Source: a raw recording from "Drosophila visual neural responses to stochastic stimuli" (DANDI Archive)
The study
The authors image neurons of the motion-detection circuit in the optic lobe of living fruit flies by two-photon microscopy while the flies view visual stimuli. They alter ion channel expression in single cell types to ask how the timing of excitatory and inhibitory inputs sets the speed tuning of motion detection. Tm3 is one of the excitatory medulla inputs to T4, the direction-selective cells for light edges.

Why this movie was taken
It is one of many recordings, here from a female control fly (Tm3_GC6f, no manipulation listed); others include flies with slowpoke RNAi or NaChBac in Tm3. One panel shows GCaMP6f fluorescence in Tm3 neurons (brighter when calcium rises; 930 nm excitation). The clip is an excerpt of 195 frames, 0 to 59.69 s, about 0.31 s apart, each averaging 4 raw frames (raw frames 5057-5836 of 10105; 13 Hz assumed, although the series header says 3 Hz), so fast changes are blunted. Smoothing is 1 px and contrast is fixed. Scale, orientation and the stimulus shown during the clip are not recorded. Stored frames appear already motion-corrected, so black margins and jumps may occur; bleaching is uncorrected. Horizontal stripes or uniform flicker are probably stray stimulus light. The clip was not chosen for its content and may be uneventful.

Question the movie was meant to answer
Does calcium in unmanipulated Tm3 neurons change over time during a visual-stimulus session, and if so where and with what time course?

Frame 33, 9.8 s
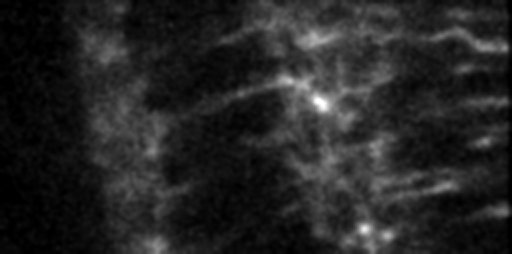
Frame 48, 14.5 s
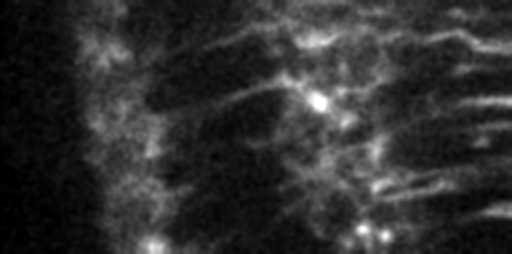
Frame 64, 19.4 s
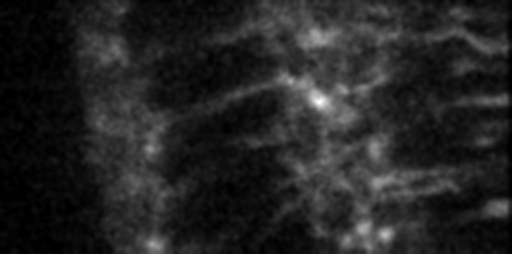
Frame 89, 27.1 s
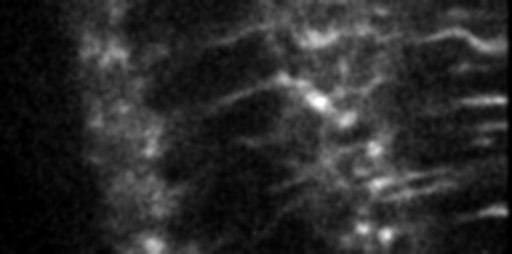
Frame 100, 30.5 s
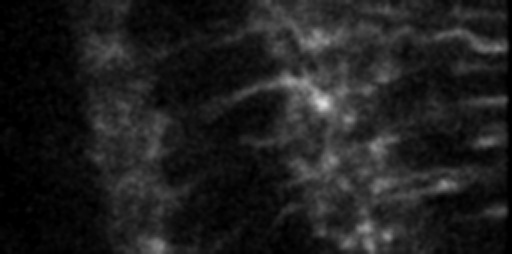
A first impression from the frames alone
Tissue displacement seems to recur with the calcium cycle, as if the fly moves in step with the probable stimulus. Seen: a blank margin beside the thick neurites is present around 9.8-13.5, 18.5-22.2, 27.1-28.9, 39.1-44.3, 49.2-51.1 and 58.8-59.7 s, mostly from late high phase into low phase. It is absent or minimal in the sampled high-phase frames at 4.9-7.1, 14.5-16.9, 33.8-37.2 and 54.5-57.8 s. A small margin on the lower side appears near 3.4-3.7, 32.3-33.8 and 52.6-53.8 s, near rises. The same focal appearance, with an extra spot at the left of the knots, returns at 4.9, 25.5, 33.8 and 54.5-56.0 s. The notes treat movement as unrelated to timing. Inference: the fly may shift posture or muscle tone with each stimulus phase. That would be a behavioural response, and also a systematic confound for calcium amplitudes. The relation is loose: the 40.9-44.3 s margin runs into a high phase.

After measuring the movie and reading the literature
Fly brain shifts loosely with visual cycle
In one fly's recording the imaged brain tissue shifts sideways, and its appearance changes, in loose step with the ten-second rise and fall of visual activity, and five other recordings taken together show the same tendency, although only two of them do so clearly on their own.

Three tests that would decide the cause could not be run: alignment to the stimulus record, shifts over the whole recording, and film of the muscles. What follows concerns one clip with six cycles, plus five comparison movies.

Tm3 arbors brighten and dim about every 10.1 s, probably following a repeated visual stimulus (the stimulus is inferred). Blank margins left by earlier motion correction show how far tissue had moved in the scan window. On the thick-neurite side the margin reaches 15 display pixels and appears in 92 of 195 frames, mostly when fluorescence is below its median. The first reader missed an opposite margin, up to 10 pixels in 44 frames, mostly when fluorescence is above it. Tissue thus swings both ways.

The signed shift has excess power at 10 s (p=0.005) and is locked to the cycle (p=0.016), with no locking at six wrong periods. Several results weaken this. Only about 28% of the variance follows the cycle. Margin onsets fall within 1 s of a drop in 5 of 7 cases, no better than chance (p=0.10). Removing single cycles lifts p above 0.05 in two of six cases.

The displacement itself is physical: corrected content stays in place (slope 0.05), and margins are measured equally well in bright and dim frames. Averaging four frames would blur such shifts, not make them. Appearance changes with the shift after the 10-s harmonics are removed (r=0.71), so focus or tilt probably changes too.

Of five other movies, two show locking alone, one is borderline, and two, including this fly's other recording, do not. Pooled, the five give p of 0.001 or less at 10 s but nothing at other periods; without the strongest movie, p is 0.010 to 0.034. A shared trigger is therefore more likely than chance, but the response is not obligatory, and its direction differs between flies.

Movement does not make the calcium cycle, which persists where tissue hardly moves sideways. Whole-field brightness is unrelated to residual sideways shift (r=0.04), though weakly related to vertical shift (r=-0.24). Single-knot amplitudes are less safe.

A motor response to the probable stimulus is the best explanation, at about 55%; the muscle is untested. A medulla imaging paper already corrects for 'muscular displacement' of the neuropil (PMC7515906), and retinal muscles are known to move the eye (PMC10103069). What is left as new is the loose timing to the visual cycle, which is useful chiefly as a warning about single-knot amplitudes. The source paper could not be opened.

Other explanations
1. Spontaneous slow movement aligned by chance, about 20%. For: loose relation, onset test p=0.10, three of five other movies not significant. Against: p=0.005-0.017 in main; pooled p<=0.001 in five movies not used to form the idea, with wrong periods null.
2. Registration error driven by changing calcium patterns, about 7%. For: shift and brightness share a period; raw frames unavailable; in 3363 residual y motion follows y shift (r=0.71, slope 0.18). Against: slope 0.05 in main; appearance tracks shift after the cycle is removed.
3. Light-evoked photoreceptor contraction or passive optical/thermal effect, about 8%. For: contraction is documented (PMC8944591). Against: it is described in photoreceptors and begins within 10 ms; here medulla shifts last seconds.
4. Stage or microscope drift, about 5%. Against: bidirectional, period near 10 s.
5. Other, including rhythmic muscle activity that itself changes visual input, about 5%. Against: same period in six movies of five flies favours an external clock.

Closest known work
Nearest: PMC7515906 (passages opened). Two-photon medulla imaging in Drosophila; corrects x-y motion 'resulting from physiologically driven movement of the visual neuropil (e.g. muscular displacement)'. Same: medulla moves, muscle suspected. Left as new: timing relative to the visual-response cycle, with an appearance change; the passages seen do not test this.
PMC10103069 (passages opened): muscles move the Drosophila retina, during visual motion and spontaneously; the housefly muscle attaches to a ridge surrounding the retina and part of the optic lobes. Differs: retina measured, not medulla.
PMC8944591 (passages opened): light-evoked photoreceptor contraction; differs in tissue and speed.
PMC6395010 (passages opened): fly brain imaging, movement artefacts separated with GFP controls; no stimulus-locked medulla shift in passages seen.
PMC12214772 (passages opened): larva; brain motion confounds fluorescence.

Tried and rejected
- My earlier statement that margin onsets sit near the falls: tested by shifting onsets in time, 5 of 7 within 1 s, p=0.10; windows of 0.6, 1.25 and 1.5 s gave p=0.23, 0.02, 0.08. Not relied on.
- My earlier '3 of 5 movies repeat': narrowed to 2 of 5 (2707 has p=0.051-0.057).
- Single-axis tests elsewhere: 3231 x power p=0.061; 2707 x p=0.36, y p=0.0025; 3363 x p=0.38; 975 x p=0.82, y p=0.14; 2891 x p=0.72, y p=0.58. In 3231, 15 s folds slightly better than 10 s (0.19 vs 0.17).
- Single-movie wrong-period tests: 3 of 36 gave p<0.05, about the chance rate.
- Lower-margin width in 3363 and 2707 is measured less exactly than the right margin. In 3363 dimming widens it (4.07 to 5.1 px), opposite to the effect seen; in 2707 detection overestimates, so its y result is weak.
- Stray light as stimulus clock: background follows arbor (r=0.98 in main); stripe measure normalised by brightness. Not independent.
- Failed scripts were rerun; last two searches returned nothing, quota spent.

Processing: each frame averages 4 raw frames, which blurs margins and hides fast twitches but should not create seconds-long 10-s shifts. Motion correction makes the margins; false correction is unlikely given the 0.05 slope. Excerpting to 780 of 10105 raw frames leaves six cycles and could make a chance match look regular; it remains the main weakness.

